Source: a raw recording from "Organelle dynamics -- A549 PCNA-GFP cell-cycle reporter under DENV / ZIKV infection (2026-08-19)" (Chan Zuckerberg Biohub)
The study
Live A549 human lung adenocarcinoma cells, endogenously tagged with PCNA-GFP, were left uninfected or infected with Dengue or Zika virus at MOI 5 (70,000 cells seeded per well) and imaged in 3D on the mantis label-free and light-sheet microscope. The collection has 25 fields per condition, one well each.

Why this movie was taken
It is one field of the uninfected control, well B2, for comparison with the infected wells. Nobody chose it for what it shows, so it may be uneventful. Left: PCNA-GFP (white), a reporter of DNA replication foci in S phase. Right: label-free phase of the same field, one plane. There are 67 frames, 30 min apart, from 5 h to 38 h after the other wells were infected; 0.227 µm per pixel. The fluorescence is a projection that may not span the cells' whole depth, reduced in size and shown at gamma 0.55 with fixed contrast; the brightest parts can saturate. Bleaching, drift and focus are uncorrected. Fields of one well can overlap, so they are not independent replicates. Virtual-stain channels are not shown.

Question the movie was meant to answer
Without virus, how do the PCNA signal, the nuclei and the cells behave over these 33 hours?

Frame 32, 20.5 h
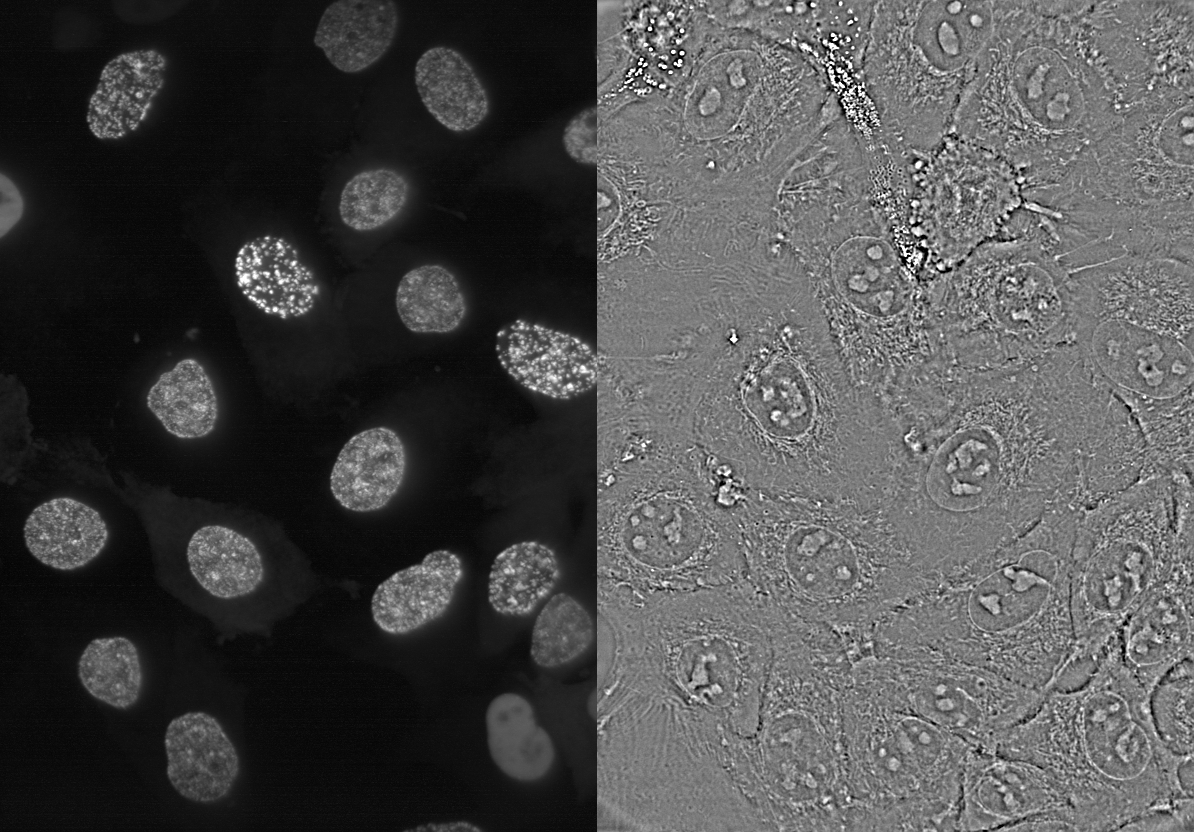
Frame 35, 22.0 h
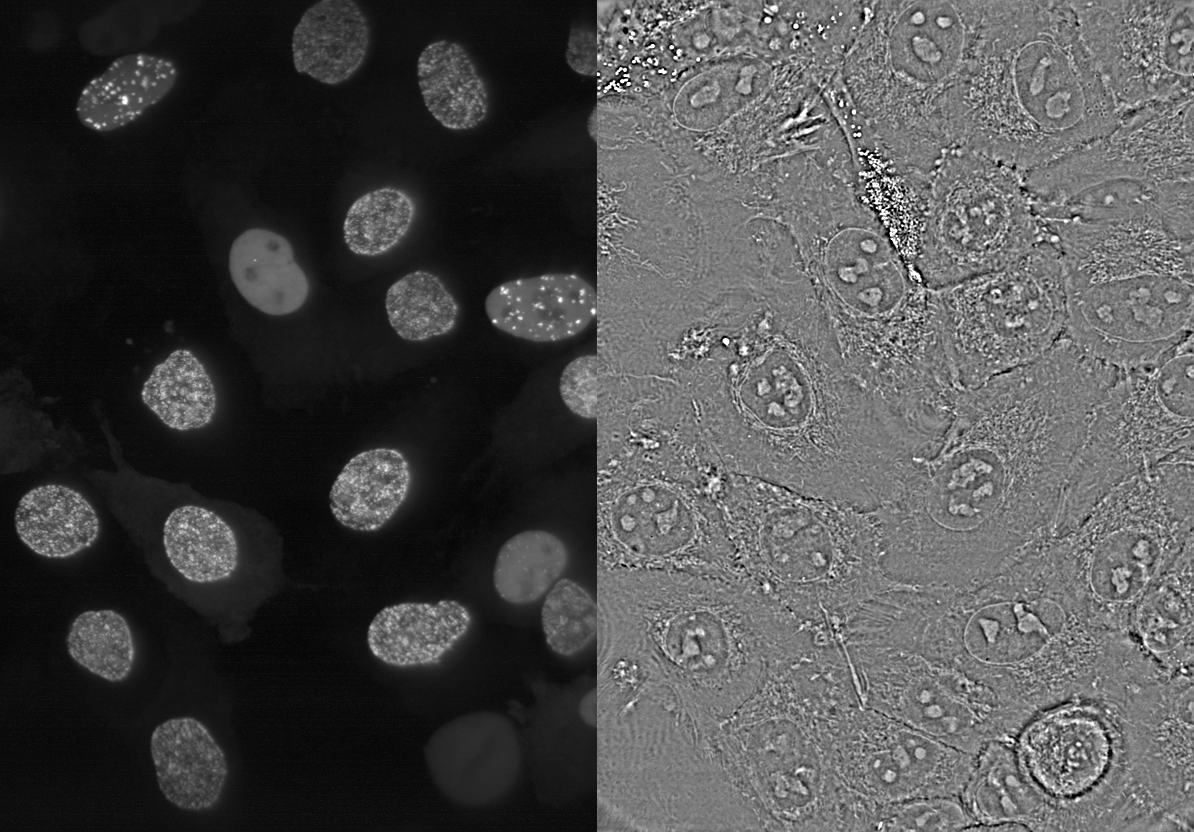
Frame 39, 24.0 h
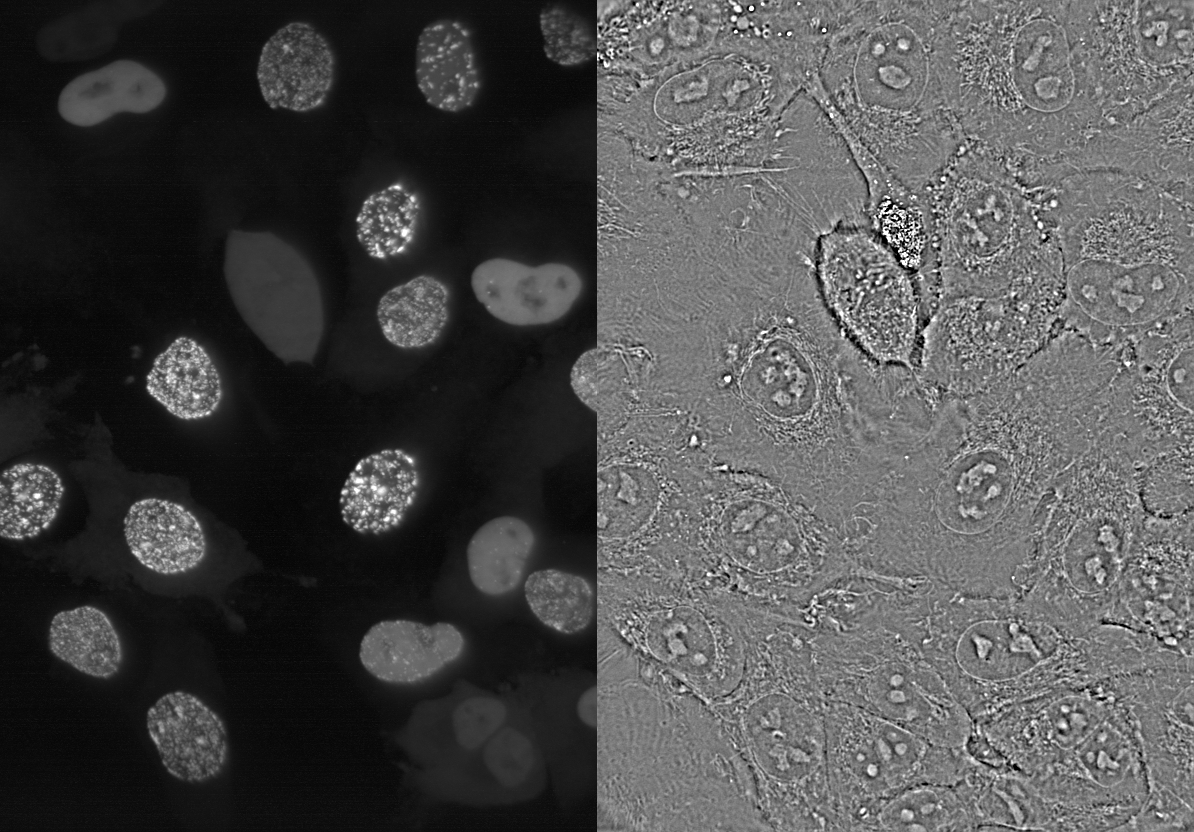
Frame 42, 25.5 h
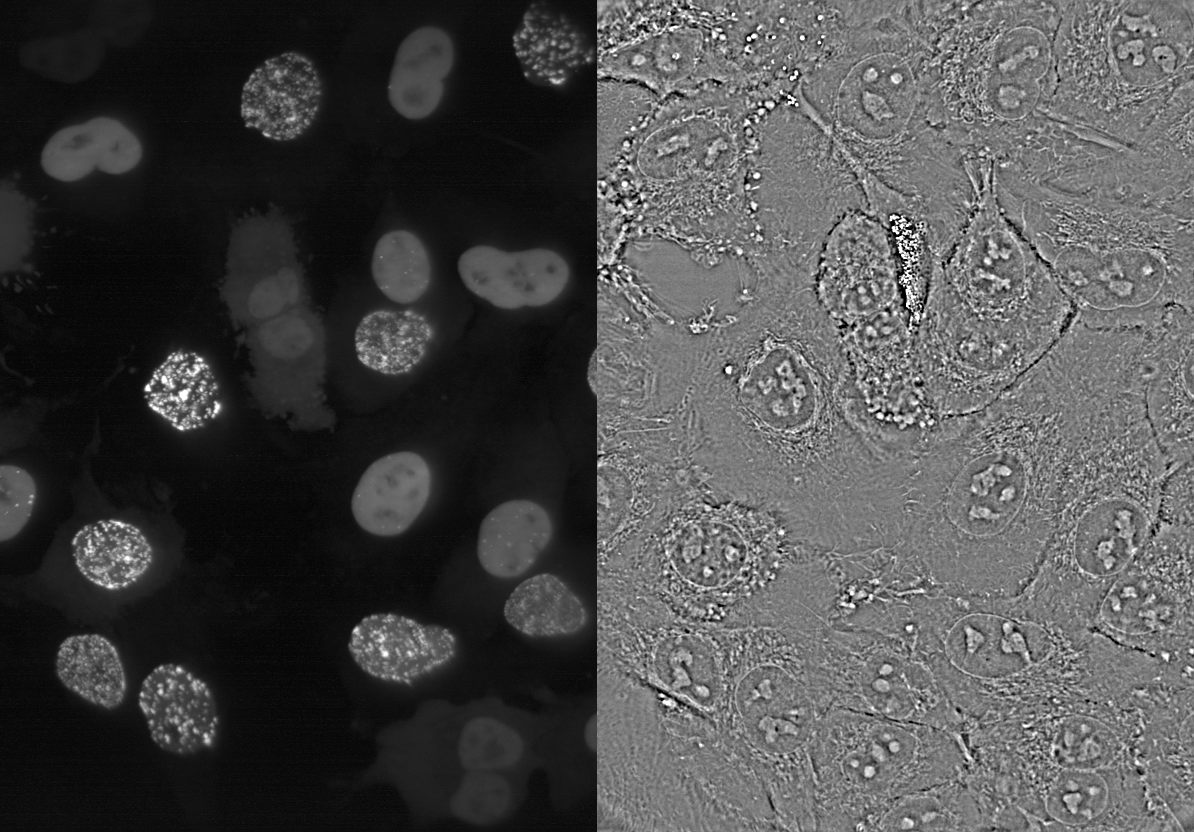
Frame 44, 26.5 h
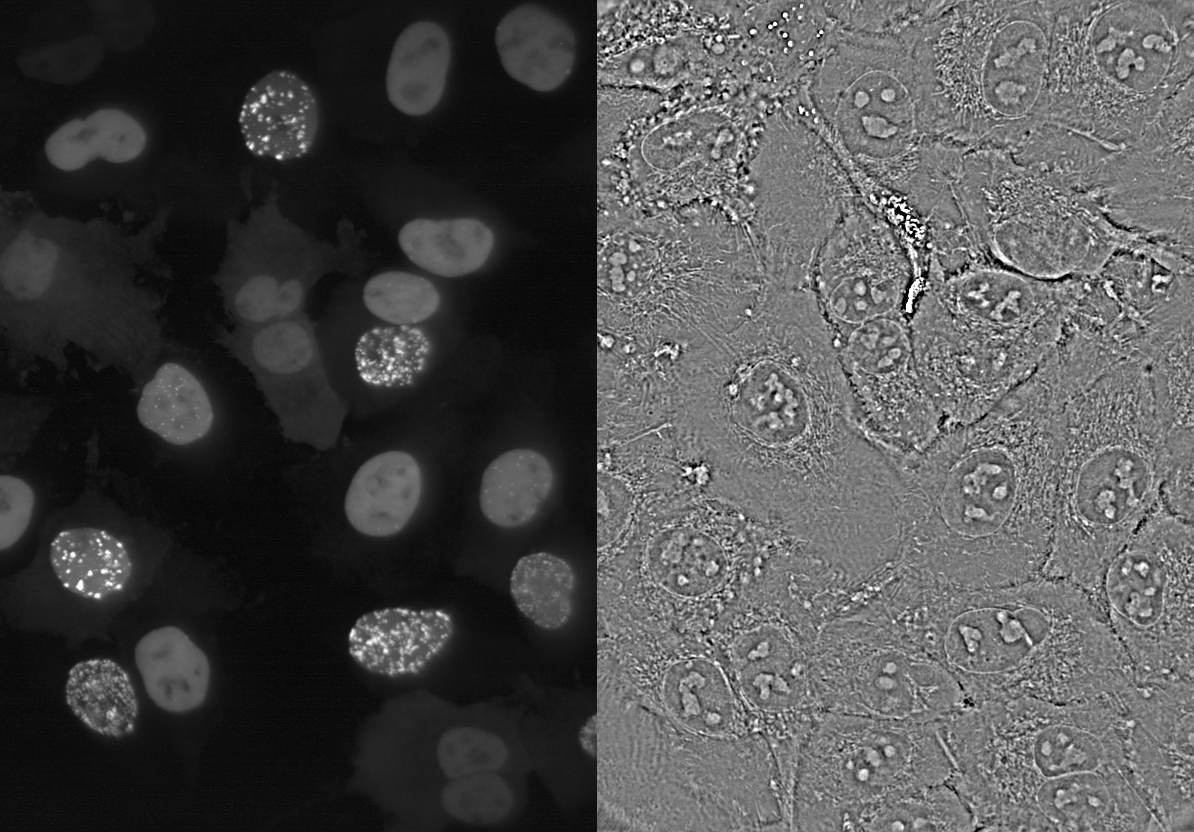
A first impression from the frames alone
Cells that finish replication but do not divide keep large, PCNA-rich nuclei beside dividing neighbours. Seen: five cells stay smooth and undivided for about 10-16 h after bulk foci vanish, while other cells leaving S in the same field divide after 1.5-6.5 h. By 33-38 h the right-hand oval, central oval and lobed nuclei are among the largest and brightest, and look larger than at 27.5 h. Established: a G2 checkpoint can hold cells or lead to withdrawal with 4N DNA, and growth can continue without division. Inference: an uninfected subpopulation may be entering a durable G2 arrest or skipping mitosis. This matters because flaviviruses are themselves studied for cell-cycle effects. Nuclear flattening could also enlarge the projected area.

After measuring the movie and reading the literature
Some uninfected cells replicate DNA, then stall undivided
In one uninfected field, 5 of 16 lung cancer cells with a known outcome finished copying their DNA but were still undivided when filming stopped 10-16 hours later, while the other 11 divided within 2-6.5 hours; none of 16 comparable cells in four other fields of the same well stalled, and the cause was not tested.

PCNA-GFP makes the end of DNA replication easy to see: bright late foci vanish and the nucleus turns smooth. Mitosis is equally clear, because nuclear PCNA disperses through a rounded cell and two dim daughters follow. I timed the interval between the two.

First, what is missing: no DNA, cyclin B1, p21 or damage marker exists, filming stops at 38 h, and the pattern did not repeat in other fields. So the state and cause of the stalled cells are untested.

Of 17 cells followed after S in this field, eleven divided in 2.0-6.5 h (median 4.5 h), one left view at 8.5 h, and five did not divide. The five had been smooth for 16, 13, 13, 11.5 and 10 h when the movie ended. Each was followed from visible S phase without rounding, and phase shows intact nuclei with nucleoli. A neighbour of one stalled cell divided at about 34 h. The first reader's central observation is right, and the projection cannot have made it, since mitoses show in the same images.

The size claim needs trimming. The five nuclei widened by only 6-12%, with fluctuations, mean PCNA fell, and integrated PCNA was flat or lower. Four of the five rank among the largest at the end, largely because they never halved while others did; pairA is small. Flattening, bleaching and a projection that may miss depth could account for the rest.

In four other fields of the same well all 16 cells with a detected S exit by frame 47 divided within 8 h, against 10 of 15 here, omitting the one lost. The difference (p about 0.02) is post hoc, and some exits were missed. Zika-field exits ended within 3.5 h. Two other control fields hold very large nuclei that stayed smooth for 33 h or about 17 h; whether they had replicated earlier is unseen.

The best reading is a prolonged G2, reversible or not. Published work shows that disturbed replication or G2 damage can do this through p53 and p21, and that G2 varies even unperturbed. Imaging light, replication stress or crowding could be the trigger. Against a damage cause, neither S length nor residual foci predict which cells stall, and fields filmed alike do not show it. Durable arrest or skipped mitosis is not shown.

The record reports none of this and has no paper. The nearest opened paper calls such arrest rare without drug; what remains new is 5 of 16 cells in a single field. Its practical use is a caution: fields of one uninfected well can differ in undivided post-replicative cells, so a virus-induced G2 effect should be judged across many fields.

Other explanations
1. Slow but reversible G2 delay, mitosis after 38 h (a form of prolonged G2; decides durability only). For: two other5 cells divided at about 8 h, two main-field cells at 6.5 h; all five censored. Against: no event after 6.5 h in this field. ~60%; cannot be excluded, and a longer recording is needed.

2. Crowding rather than damage as the trigger. For: this field has the most nuclei (23 at f65 against 13-19) and only this field shows the stall. Against: contact inhibition classically acts in G1; pairB and others divided in the same patch. ~20%; not tested within cells.

3. Nuclear flattening, projection depth and bleaching, not growth, behind the size change. For: flat integrated PCNA with +6-12% area and falling mean. Against: 3D volume unavailable. ~60% for the size change; does not explain non-division.

4. Tracking error or missed mitosis at 30 min sampling. Against: continuous strips; mitosis appears as nuclear PCNA dispersal and dim daughters in dividers. <3%.

5. Virus effect: excluded by design (uninfected well).

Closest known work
Nearest, passages opened: PMC5364389 (Barr 2017). Live RPE1 cells with p21-GFP, and mRuby-PCNA in some experiments; 8/32 (25%) aphidicolin-treated cells arrest in G2, a phenotype 'rarely observed in unperturbed cells', dependent on p53/p21. Same: cells finish S, then stall before mitosis among cycling cells. Different: RPE1, drug, p21 readout; here A549, no drug, no marker. What is left as new: only that 5 of 16 followed cells did this in one uninfected, undrugged A549 field, not repeated in four others.

PMC12316910 (Sobajima 2025; passages opened): G2 DNA damage makes RPE1 bypass mitosis into a tetraploid G1-like arrest; without p53 or p21 cells hold in G2 for up to ~20 h. Damage was induced and ploidy measured there.

PMC5418196 (passages opened): damaged cells exit from G2 through nuclear cyclin B1 and APC/C-Cdh1.

PMC6423720 (passages opened): G2 timed by PCNA foci, highly variable between unperturbed cells; damage in S lengthens G2.

PMC5464964 (passages opened): endogenous PCNA reporter and the S/G2 criterion used here; PCNA falls in quiescence.

PMC10659931 (abstract only): enlarged cells withdraw permanently. PMC10620154, PMC12738901 (abstracts only): imaging light disturbs mitosis or is gauged by mitotic timing.

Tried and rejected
PCNA accumulation after S exit: rejected, integrated signal flat or falling overall (+5 to -15%); small gains could be hidden by uncorrected bleaching or missing depth. Longer S phase as predictor of stalling: no separation. Residual late foci as predictor: no separation. General late failure of mitosis in the well: rejected, cells leaving S at f49-63 still divide. Re-replication: none of the five returns to S. Repetition in other fields: negative, 0 of 16. Also against the reading: pairA is not large, and the sizes of the right and left nuclei fluctuate. Lobed cell: loses most foci at f37-40, regains them, then loses them again at f47; a real S-phase pause or focus, not pursued, and its second exit was used. The tracker misses some exits and three main-field events (MR, BLmid, BLS) were added by eye, so denominators are incomplete, and only the main field received such additions.

